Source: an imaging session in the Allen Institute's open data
# One picture, shifting casts: eye position and a first hour with new pictures in deep visual cortex

Two neurons in a mouse's primary visual cortex prefer the same photograph. It flashes again and again, unchanged, and they take turns. One answers every flash for fifteen seconds while the other stays quiet, and then they swap. They look like rivals inhibiting each other. But the swaps come when the mouse moves its eye, by about five degrees.

Such dependence was the rule in this recording, made on the day the mouse first saw these pictures. About two thirds of the picture-driven cells cared where the eye pointed, although the head was fixed and the pictures filled the screen. Eye position predicted their fluctuations about three times better than running or pupil size did. Two slower processes also changed the cast. Over seconds, some cells grew more responsive with repetition while others adapted. Over the hour, some cells abandoned their picture almost entirely. Through all this, the population kept reporting which picture was on the screen.

## The circuit and the experiment

The cells are excitatory neurons 375 micrometres below the surface of primary visual cortex (V1), in one four-month-old male mouse. That depth is probably the upper part of layer 5. Neurons there combine input from the thalamus and the layers above, and send output to other cortical areas and to structures such as the striatum and superior colliculus. Each responds to a limited patch of the retinal image, its receptive field.

A two-photon microscope followed 97 cells, 31 times a second, through the calcium indicator GCaMP6f. Most are cell bodies, but some faint or irregular ones may be dendrites. A response here is the rise in fluorescence after a flash, as a percentage of resting brightness, and it can exaggerate differences in firing. It excludes the glow of the neuropil, the surrounding mesh of axons and dendrites.

The mouse stood on a running disc. A natural picture appeared for a quarter of a second every three quarters of a second, and licking when it changed earned water. Licking too early postponed the change. The mouse had trained on other pictures, so all eight were new. The hour held 4,619 flashes, 202 changes and 189 omitted flashes. Grey screen came before and after, and a short repeated film ended the session.

## The cells identified pictures that the mouse largely ignored

Activity began to rise about 80 milliseconds after a picture appeared. Of the 97 cells, 63 were reliably driven by at least one picture, and 31 of those by only one. Each picture drove between 7 and 25 cells. The median response to a cell's best picture was 10%, but one cell averaged 185% and supplied 16% of the whole population's response. Most of the other cells seem simply to have lacked the right stimulus, since 23 of the 34 responded reliably to the film.

This sparse code was accurate. A classifier reading the cells named the picture on 97% of held-out flashes, and on 95% of first flashes after a change.

The mouse, however, earned water on only 38 of 197 scored changes. It licked just as often, 5 times in 26, on sham trials in which the picture stayed the same. For about two thirds of the hour it cycled through running, stopping and licking, with a median of 3.9 seconds between lick bouts. On 29 of its 38 successes it had already slowed before the picture changed. Vision may have helped a little: of 67 changes that fell in pauses between these bouts, 26 drew a lick, where timing alone predicted 17. In the remaining third of the hour the mouse mostly ran without licking, and the cells still identified 92% of changed pictures. The poor performance therefore probably arose in how the information was used, beyond this circuit.

## A few degrees of eye movement exchange the responding cells

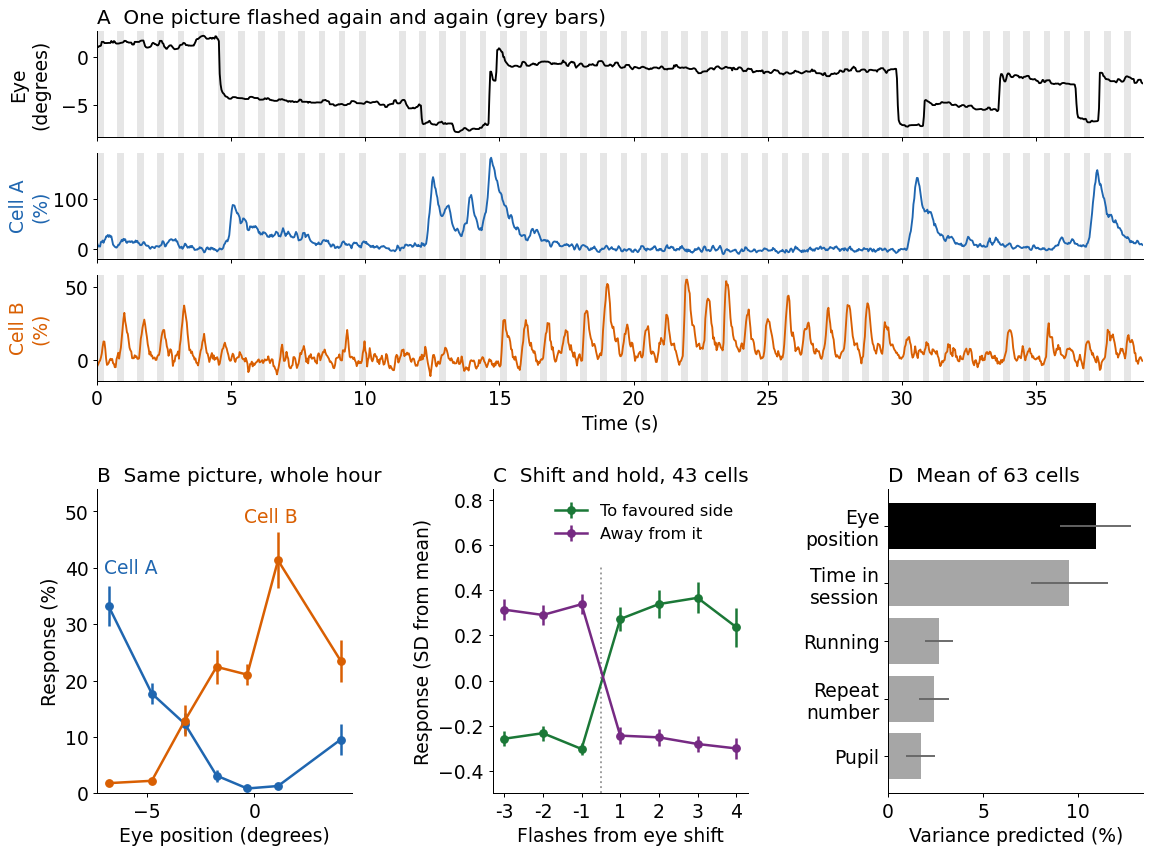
The eye, which could be tracked on four flashes in five, moved mostly sideways. It spent 90% of the time within about 11 degrees horizontally and 3 degrees vertically. It shifted by more than 2 degrees roughly every 4.5 seconds, typically by 4 degrees. These angles rest on an assumed eye size and camera scale. Head-fixed mice are known to make mainly horizontal saccades, averaging 6.7 degrees (King and colleagues, 2023).

Panels A and B show the two cells from the opening. With the eye about 7 degrees to one side, cell A responded at 33% and cell B at 2%. With the eye near the middle of its range, cell A gave 1% and cell B gave 21%.

In all, 43 of the 63 driven cells depended on horizontal eye position, after allowing for running, licking, pupil size, brain motion and elapsed time. When the eye record was deliberately misaligned in time, hardly any passed the same test. Twenty cells favoured one side and 23 the other. Between the outer quarters of the eye's range, 6 to 9 degrees apart, their responses differed by a median factor of 2.7. In about a third of them the factor exceeded five.

The change was complete by the first flash after an eye shift, and it persisted while the eye held still (panel C). Of the 43 cells, 42 stepped in the direction predicted from their other flashes. All 43 kept their preference when the eye had been steady for 1.5 seconds, so a brief burst accompanying the saccade cannot be the explanation.

Eye position predicted an average of 11% of a driven cell's flash-to-flash variance in held-out data, and 66% in the most extreme cell (panel D). Time in the session predicted 10%, running 3% and pupil size 2 to 4%. Quick sideways movements of the brain predicted none. All measured factors together reached 26%, so most variability remains unexplained.

Two mechanisms could produce this. The cells might receive a signal about the eye's angle, which would raise or lower their responses to every picture alike. Or the eye might simply slide a different part of the picture into each receptive field. The evidence favours sliding. Fifteen cells depended on eye position for two or more pictures, and eight of them favoured opposite sides for different pictures. A readout trained on one picture recovered eye position for that picture, explaining 43% of its variance overall, but readouts trained on the other pictures failed.

Receptive fields were not mapped, so this remains an inference. It implies that these deep cells are sensitive to the placement of features within a few degrees. A cell's preference for a picture is then really a preference for one view of it.

## Cells that seem to compete are often sharing an eye

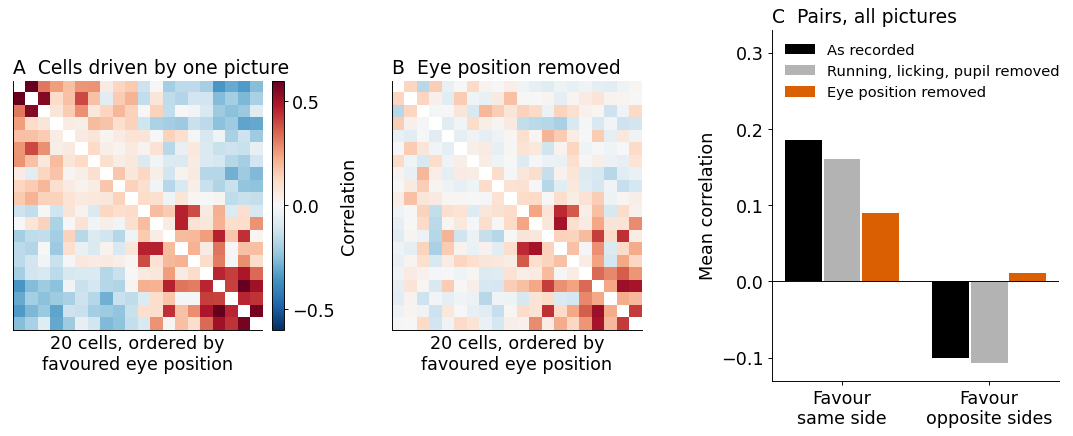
Cells driven by the same picture fluctuated together only weakly on average, with a correlation of 0.05 across its flashes. That average hid opposing groups. Panel A shows a clear case, in which 20 cells form two camps that are correlated within and anticorrelated between. The opposition largely disappears once eye position is accounted for (panel B).

Across pictures, about 30% of co-driven pairs consisted of two cells that both depended on eye position. Pairs favouring the same side had a correlation of 0.19, and pairs favouring opposite sides had −0.10. The sides were assigned from one half of the flashes and the correlations measured in the other. Accounting for eye position halved the first figure to 0.09 and brought the second to 0.01. Accounting for running, licking and pupil size left them at 0.16 and −0.11 (panel C).

The apparent competition between these camps thus needs no mutual inhibition. One eye movement probably brings a good feature to some cells and takes it from others. The groups were not local clusters either, since correlation barely fell with distance. A recent preprint reports that far smaller eye movements account for nearly all shared variability in the foveal V1 of marmosets (Ressmeyer and colleagues, 2026).

Here the eye's share was more limited. The most opposed tenth of all co-driven pairs, chosen without regard to the eye, had a correlation of −0.22. Horizontal eye position explained about half of this, leaving −0.11. Allowing also for slow changes over the hour left only −0.03. Likewise, the strongest shared pattern followed eye position for only two of the eight pictures, and time in the session for most of the others. The positive correlation left within camps could reflect local connections, common input or imperfect eye tracking.

## Within the first hour, some cells abandon their picture

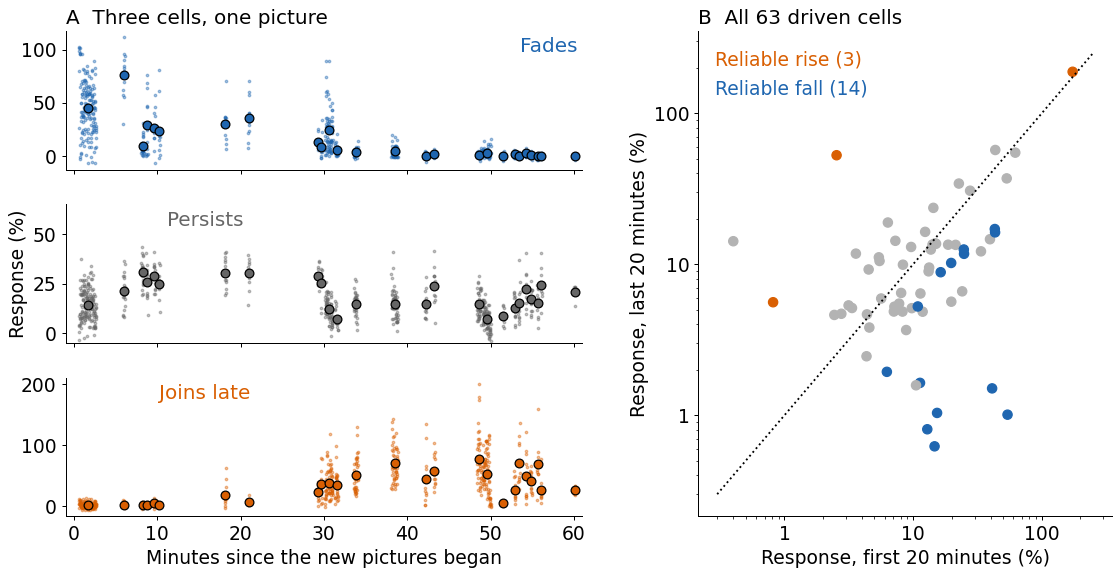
The mean population response fell by 40% from the first ten minutes to the last ten. Nearly half of that fall had happened by the second ten minutes. The mouse also ran less as time passed, but responses during running alone still fell by about 30%. The neuropil's response fell by 40% too, while its resting brightness held within 1%, so the signal was not simply dimming.

The loss was very uneven (panel B). After allowing for horizontal eye position, running and licking periods, 14 of the 63 cells declined reliably and three rose, one of them only slightly. Pupil size and vertical eye position also drifted over the hour, but the strongest losses remained when early and late flashes were matched for gaze and running. The 14 fading cells kept a median of one third of their response between the first and last twenty minutes. Five kept less than a tenth.

Panel A shows three cells answering the same picture, with small dots for single flashes and large dots for runs of repeats. One fell from 41% to about 2%. One carried on. The third barely responded during the first ten minutes and averaged 53% in the last twenty. Three of the five near-total losses involved this one picture and were complete soon after the half hour, as the newcomer arrived, which hints at a common cause. The code survived with some damage: a classifier trained on the first twenty minutes scored 96% in the middle twenty and 88% in the last.

The focal plane probably slipped during the hour. The field slid about 15 micrometres sideways, and cells brightened or dimmed along one shared time course. This is an unlikely explanation for the strongest losses, because the fading cells were still visible and still able to fire. Their largest late transients, including those during grey screen and the film, were a median 86% of their largest early ones. Focus may have contributed, however. Across cells, changes in resting brightness correlated with changes in response (0.3 to 0.4), and the late joiner brightened by 10%. Its recruitment is less secure than the fading.

Other work shows that familiar pictures evoke less activity than new ones in the upper layers of visual cortex in this task (Garrett and colleagues, 2020). Layer 4 cells also respond less as a grating becomes familiar over days (Kim and colleagues, 2020). This session may have caught the beginning of that process in deeper cells. My guess is that experience weakens the drive to these cells, or strengthens their inhibition, so that those near threshold drop out. No familiar pictures were shown for comparison, so learning cannot be separated from other slow changes in the animal.

## Some cells build up with repetition while others adapt

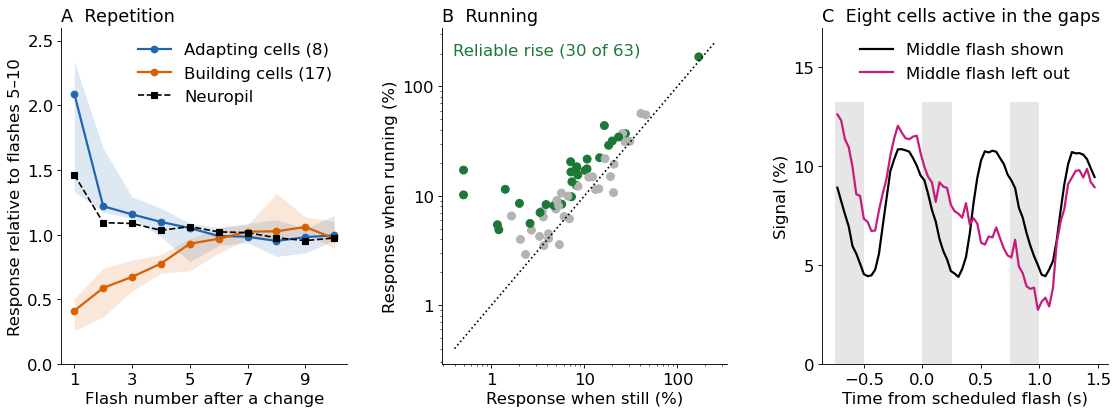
A simple way to detect change is to adapt to whatever repeats, so that anything new evokes more activity. The neuropil behaved this way. Its response to the first flash of a changed picture was 1.46 times its response to flashes five to ten, and most of the excess had gone by the second flash (panel A).

The cells were divided. Eight adapted reliably, starting at about twice their later response. Seventeen did the opposite. They started at a median of 0.41 of their later response and needed about five flashes, or three seconds, to approach it. For these cells, a change to their best picture evoked their weakest response to it. The tendency was a stable trait, correlating at 0.75 between alternate runs of the picture. It held when the eye stayed put and during stretches without licking or reward.

Which kind is commoner remains open. Best pictures were judged mostly on repeats, and giving first flashes equal weight left 15 building and 10 adapting cells. With little neuropil removed, adapting cells outnumbered building ones.

Fourteen of the 17 building cells were in the brighter half of the population. Six of the eight adapting cells were in the fainter half, where leftover neuropil signal is a greater concern. Leftover calcium probably does not explain the build-up. After an omitted flash, the building cells' fluorescence fell most of the way back to rest, yet their next response kept 92% of its size.

The opposing trends largely cancelled. The average cell response to a change was 1.02 times the later response, or 1.1 to 1.3 times with milder removal of neuropil. Its distribution shifted a little. Weaker responses were larger on the first flash, while the 21 strongest pairings of cell and picture, chosen on separate flashes, began at 0.9 of their later size. A picture's five most responsive cells supplied 40% of the activity at first and 45% later. A changed picture thus evokes a slightly broader response than a repeated one.

Both depressing and sensitising cells are known in layer 2/3, where the balance depends on parvalbumin and somatostatin interneurons (Heintz and colleagues, 2022). A plausible mechanism here is that a surge of input at a change recruits strong inhibition. As the surge subsides, the building cells are released. Interneurons were not recorded, so this is a hypothesis.

## Running pushes the cells in one direction

Eye movements raised some responses and lowered others, but running almost only raised them. Thirty of the 63 cells responded reliably more during running, and none responded reliably less (panel B of the last figure). The median cell's response was 1.5 times larger, after allowing for eye position, pupil size and time. Pictures were identified on 99% of running flashes and 90% of stationary ones.

This mouse ran during about three quarters of the flashes, and its stops were often brief pauses to lick. Even so, 54 of the 63 cells leaned towards larger running responses on flashes without licks. Allowing for licking and brain motion as well left 20 reliable cells.

Running did less without a picture. On the final grey screen, the most active cell had twice as much signal during running, but the rest together showed no clear change. That is a weak test, since most cells hardly fired and the mouse stood still for only about 40 seconds. It fits earlier work in more superficial layers of V1, where running amplifies visual drive more than it excites cells directly (Niell and Stryker, 2010; Pakan and colleagues, 2016). The amplification probably involves neuromodulators and altered local inhibition.

## Cells active in the gaps answer the picture just past

Eight cells became active in the grey gaps after particular pictures, peaking 0.3 to 0.5 seconds after the picture vanished (panel C of the last figure). The count ranged from four to twelve depending on how much neuropil was removed. Their signal fell during each flash, so they looked like cells that are suppressed by pictures or that anticipate the next one.

Omissions distinguish these readings. A cell that was merely released by grey screen, or was awaiting a picture, should keep firing when a flash is left out. These cells wound down instead, and rose again only after the next real picture ended. They need a picture to disappear. Several were also driven in the ordinary way by a different picture, so the timing belongs to the pairing of cell and picture.

Rebound from inhibition could explain this. So could a receptive field for which the return to grey supplies the preferred contrast. Evidence for active suppression during the flash was weak, because it depended on how much neuropil was removed, and calcium reveals little inhibition in cells that are already quiet. No cell showed a reliable rise of more than 1% to the omission itself.

## What this circuit appears to do

In this one field of one mouse, deep excitatory cells reported the current retinal image sparsely and accurately, with little sign of expectation and only a weak net signal of change. Which cells carried the report depended on the last eye movement, the last few flashes and the time in the session. Running mainly set its strength.

Enough cells overlapped between these casts for picture identity to survive. A classifier trained with the eye to one side still named 81 to 89% of pictures with the eye to the other. An area downstream could therefore recognise the pictures by pooling a few dozen such cells, while any single cell would often mislead it.

